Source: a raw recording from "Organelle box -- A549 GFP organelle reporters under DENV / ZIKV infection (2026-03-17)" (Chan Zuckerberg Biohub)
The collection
Live A549 human lung adenocarcinoma cells, each well carrying one GFP-tagged organelle marker, were imaged in 3D every 6 hours on a spinning-disk confocal in two uninfected wells, a Dengue-virus well and a Zika-virus well. With this marker there are 18 uninfected, 9 Dengue and 8 Zika fields.

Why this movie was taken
It is one uninfected control field, from well B1, for comparison with the infected wells. Left panel: GFP-tagged NPM1, a nucleolus marker, as the archive's maximum projection, which may not span the whole cell depth; shown at reduced size with gamma 0.7 and fixed contrast, so the brightest parts can saturate. Right panel: label-free phase of the same field, a single plane, reconstructed from brightfield. Scale 0.353 µm per pixel. Only 5 frames, at 0, 6, 12, 18 and 24 h after the first, so cells can move, divide or detach unseen between them. No correction for bleaching, drift or focus was added. Fields of one well may overlap and are not independent replicates. The field was not chosen for what it shows and may be uneventful.

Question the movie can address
Without virus, what happens over 24 h to the NPM1 signal, and to the number, shape and arrangement of the cells, if anything?

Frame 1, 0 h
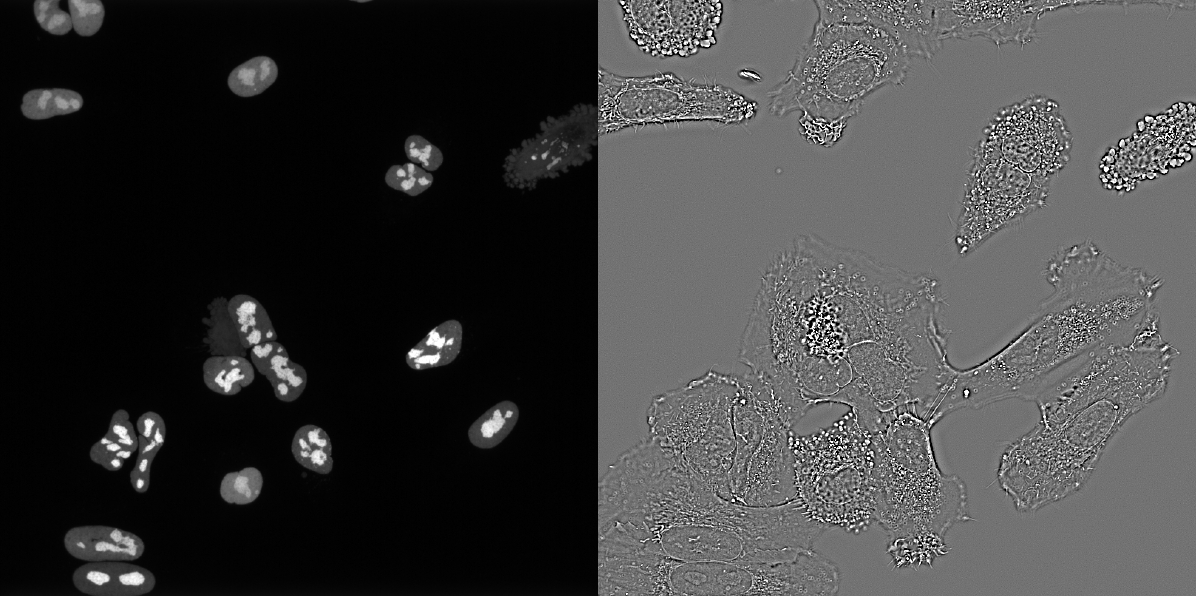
These A549 lung carcinoma cells carry GFP-tagged NPM1, an abundant protein of the granular component, the outer nucleolar layer where ribosomal subunits are assembled. NPM1 is known to form pentamers that bind rRNA and arginine-rich proteins and condense with them [PMC5827731], while exchanging with a nucleoplasmic pool. Ribosome production therefore tends to keep it concentrated, whereas Pol I inhibition, some stresses and mitosis disperse it. This uninfected field shows how much NPM1 and the cells change without virus, as the baseline for Dengue and Zika.

At the start, most of the roughly 17 nuclei hold several irregular, lobed nucleoli over a dimmer nucleoplasm, the usual look of actively growing cancer cells, though activity is not measured here. Many cells are spread and touching in a loose patch, and about half of the substrate is open for growth or migration.

The nuclei fall into two groups. In most, nucleolar NPM1 is at least four times the nucleoplasmic level. In five it is only about twice, over a brighter nucleoplasm: four flat or spread nuclei near the upper edge and one in a beaded, granular cell of the patch. Because healthy-looking cells share this weak contrast, it probably reflects the cell's own NPM1 or reporter level more than stress. A heavily blebbed cell at the field's edge has dim NPM1 throughout its body and only small bright remnants inside, and a similar dim body lies against the central nuclei. These could be dying or mitotic cells; one frame cannot decide.

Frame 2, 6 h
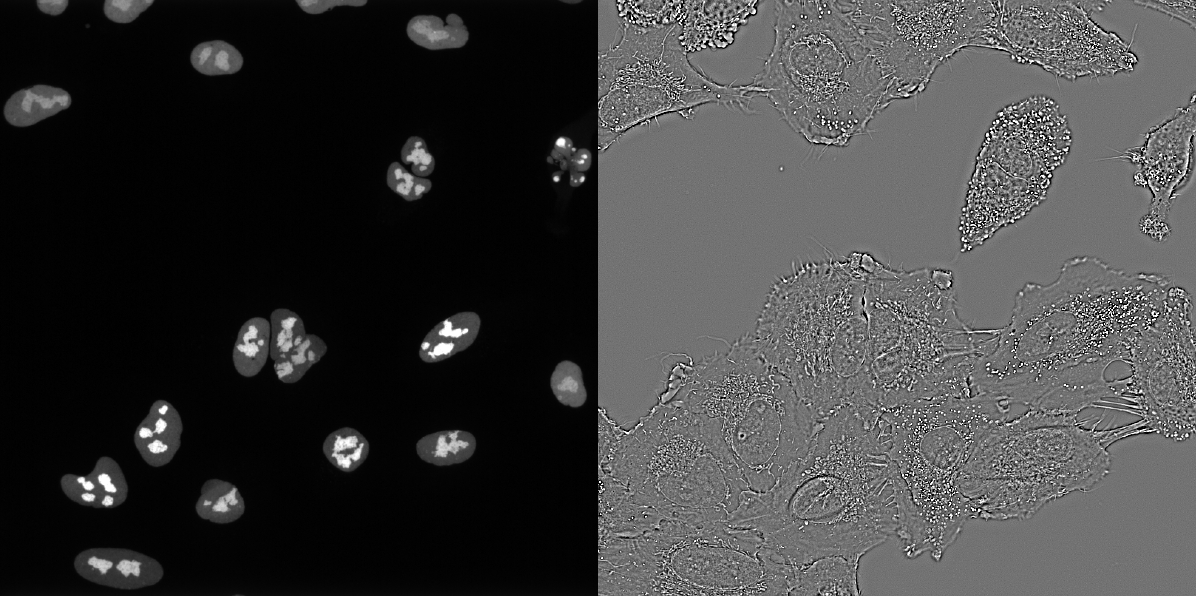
Without virus, most cells keep NPM1 concentrated in nucleoli while they spread and rearrange. The central patch now reaches the cells beside it, with thin strands drawn between them, probably through protrusion and migration. The visible nuclei rise to about 19, but several lie at the edges, so entry into the field may explain this, and no division is seen.

Two nuclei that lay crumpled face to face at 0 h, with a cell border between them, have moved apart, smoothed and grown by roughly a third. This fits sister cells early in interphase, whose nuclei import protein and expand, with their many small nucleoli now more compact, perhaps through coalescence. A lobed nucleus can therefore relax within hours.

Where the granular cell with weak nucleolar contrast lay, a flat cell now has a darker nucleoplasm and clearer nucleoli. Stress-released NPM1 can return in other cells [PMC5133708], but the neighbouring groups keep their contrast and another weak-contrast nucleus has appeared elsewhere, so a change of cell is at least as likely as recovery.

Where the blebbed cell lay, a thin, attached cell holds several small nuclear fragments with bright round NPM1 spots. This is probably the same cell, either undergoing apoptosis or left micronucleated by a failed mitosis. The dim central body is gone, its fate unseen.

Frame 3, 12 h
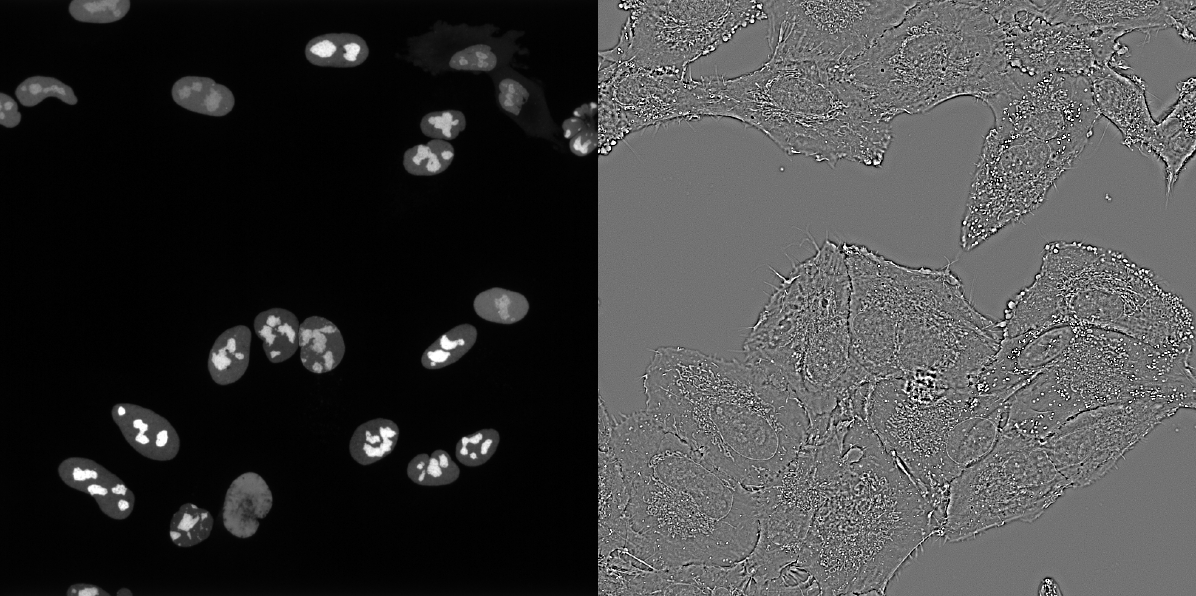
Most cells again keep NPM1 in lobed nucleoli, but one in the lower patch has lost that compartment: its large, indented nucleus is evenly filled with NPM1 and flecked with small dark areas. The cell is still spread and NPM1 has not flooded the cytoplasm, so this is probably late prophase, when nucleoli dissolve and chromosomes condense before the envelope opens. Nucleolar stress could look similar.

Near the upper edge, two neighbouring nuclei have weak nucleoli and dim NPM1 throughout their cell bodies. They may be recent daughters still reimporting NPM1, although leaky or damaged cells would also fit. In the lower patch, two smaller nuclei lie side by side near where one lay at 6 h, another likely but unseen division.

About 23 nuclei are now visible, from division, entry and separation of overlapping nuclei. The upper cells have spread to meet the formerly isolated cell, which holds two nuclei. The fragmented nucleus at the edge, if the same one, persists, making micronucleation more plausible than rapid apoptosis.

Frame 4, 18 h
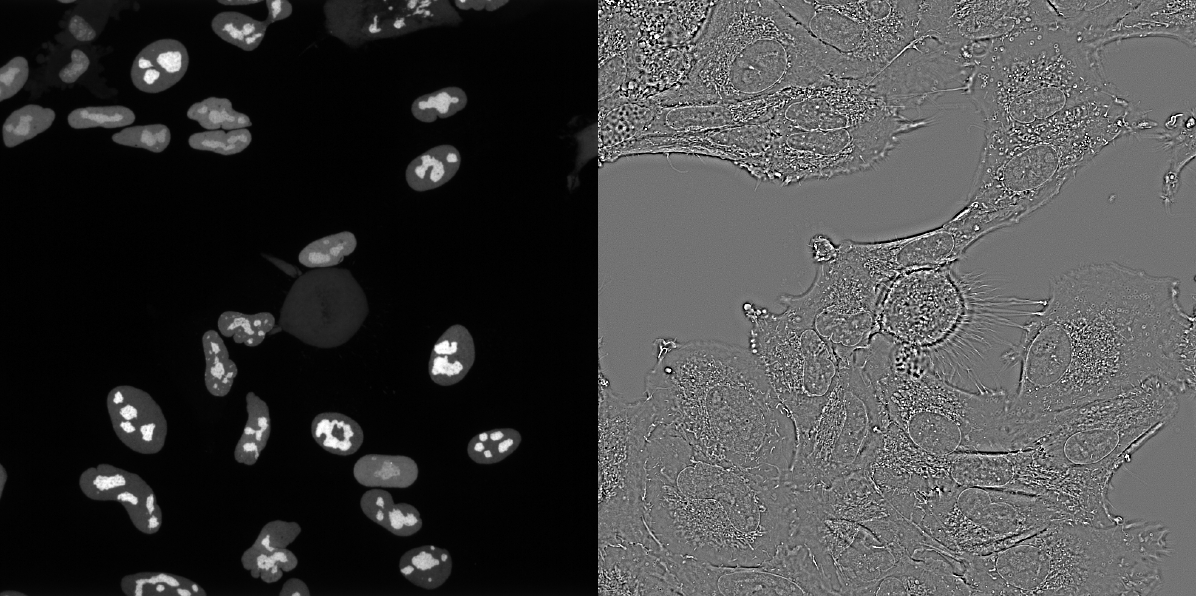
One cell is now clearly in mitosis. It has rounded up in the central patch, anchored by retraction fibres, with NPM1 spread evenly and dimly through the whole cell and no nucleoli. A faint dark band across its middle probably marks chromosomes at the metaphase plate. In other cells, CDK1 phosphorylation is known to weaken NPM1–RNA binding and shut down Pol I, and envelope breakdown lets the freed protein mix through the cytoplasm.

The smooth, nucleolus-free nucleus from 12 h is gone. The nearest nucleus is now deeply lobed like petals but has bright nucleoli, so the cell may have divided or left mitosis unevenly, unseen. In the upper patch, two closely apposed nuclei with matching crumpled outlines are likely recent daughters of the single nucleus there at 12 h. That nucleus also had weak nucleolar contrast, so the weakness is probably inherited rather than a sign of division. At the upper edge an NPM1-filled thread joins two nuclei, perhaps a chromatin bridge.

About 30 nuclei are now visible, probably from division plus entry. Cells now bridge the upper and central groups, closing part of the gap. Three upper cells have NPM1 in their cell bodies: two neighbours with small, weakly marked nuclei, and one at the edge around bright fragments. Leaky envelopes, incomplete reimport after mitosis or damage could explain them.

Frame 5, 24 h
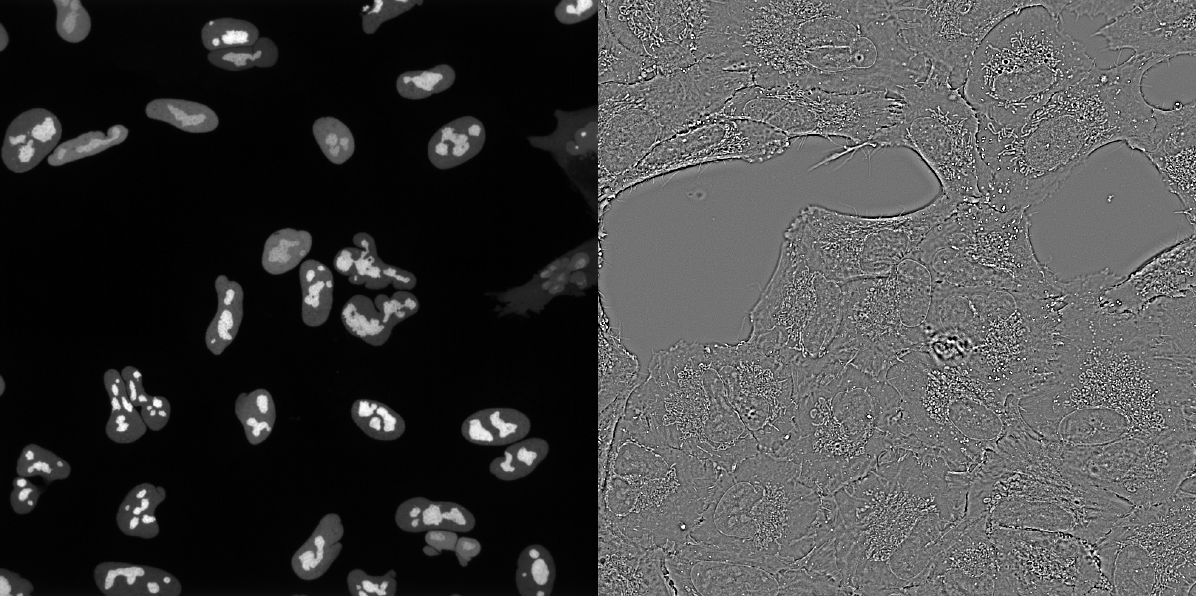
The mitotic cell has probably completed division and rebuilt its nucleoli. Where it stood rounded at 18 h, two spread, mirror-like nuclei now lie face to face, with NPM1 back in bright, branching nucleoli and little left in the cytoplasm. Known mitotic exit fits this: CDK1 activity falls, Pol I restarts and imported NPM1 condenses around new rRNA. Both nuclei are deeply lobed, so the envelope may have re-formed around unevenly spread chromosomes, although the split itself was unseen.

A second division probably occurred in the lower patch. Where one large, smooth nucleus lay at 18 h, two dumbbell-shaped nuclei press against each other with an apparent cell border between them, much like the pair seen near here at 0 h. Since that earlier pair smoothed within 6 h, some of this lobing may be temporary. Other nuclei look more abnormal: two bodies joined by a faint NPM1-filled bridge, a group of small nuclei with weak nucleoli, and a cell at the edge holding several fragments with NPM1 in its cytoplasm. Faulty chromosome segregation, with leaky envelopes in the last, is plausible and needs no virus.

Roughly 35 nuclei are now visible, about twice the start, probably from division plus entry. Spreading cells have nearly enclosed the remaining gaps and cover over four-fifths of the field. Most still concentrate NPM1 in nucleoli, so this field shows no general NPM1 release over 24 h, but marked cell-to-cell variation.

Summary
Uninfected A549 cells keep most GFP-NPM1 in nucleoli, where its known binding to rRNA and proteins holds it in a condensate that exchanges with the nucleoplasm. Mitosis reversibly dissolves that compartment, and the movie samples parts of this cycle.

At 0 h, about 17 nuclei sat in loose groups, mostly with lobed nucleoli. By 6 h the central cells had spread and touched their neighbours, and a crumpled face-to-face pair had separated, smoothed and grown. At 12 h one lower nucleus held evenly spread NPM1 without nucleoli, probably late prophase, though nucleolar stress remains possible. At 18 h a rounded cell, anchored by retraction fibres, had dim NPM1 throughout, as expected once the nuclear envelope opens. At 24 h two lobed, mirror-like nuclei near that place carried bright, branching nucleoli, consistent with division and nucleolar reassembly, although neither was seen happening.

Meanwhile cells spread, bridged the upper and central groups by 18 h, and nearly enclosed the gaps by 24 h. Some nuclei were fragmented or strongly lobed.

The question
The movie answers partly. Without virus, NPM1 stays nucleolar in most cells in all five frames, with no field-wide release. Individual exceptions are the smooth nucleus at 12 h, the mitotic cell at 18 h, and cells with cytoplasmic NPM1 at 0, 12, 18 and 24 h. Visible nuclei rise from about 17 to 35, counting partial nuclei and some fragments, so this is not a cell count; division and entry cannot be separated. Cells go from scattered or loosely grouped, covering about half the field, to a nearly continuous sheet covering over four-fifths (0 versus 24 h). Six-hour gaps prevent secure tracking, saturation limits intensity comparison, and one field cannot represent all controls, though fragmented nuclei and cells with cytoplasmic NPM1 also occur in other uninfected fields.

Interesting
Nuclei fall into two groups from 0 h on. In about a quarter to a third, including most at the upper left, nucleolar NPM1 is only about twice the nucleoplasmic level; in most others it is four to eight times. Both groups occur in three other uninfected fields, from two wells, and in one Zika field, and a likely daughter pair at 18 h matches the weak nucleus that lay there at 12 h. Two inherited reporter or NPM1 levels are therefore likelier than passing stress. Confidence is high for the two groups, low for the cause. Genotyping sorted cells, staining total NPM1, lineage tracking and 5-EU labelling of new rRNA would test it.

Lobed nuclei are common, including the likely daughters at 24 h and two dumbbell-shaped nuclei pressed together where one smooth nucleus lay at 18 h. A similar pair at 0 h had smoothed by 6 h, so lobing may partly be a temporary stage after mitosis. Faint NPM1-filled bridges at 18 and 24 h and fragmented nuclei suggest faulty segregation as well. Confidence is high for the shapes, low for the cause. Imaging H2B and lamin every few minutes, with untagged and unilluminated controls, would help.

NPM1 fills the cell body around fragments or bright nucleolar remnants in several cells. Envelope rupture, death or incomplete reimport after mitosis could explain it; confidence in any one is low. A nuclear-import reporter, BAF (which gathers at ruptures) and a caspase dye would separate them.

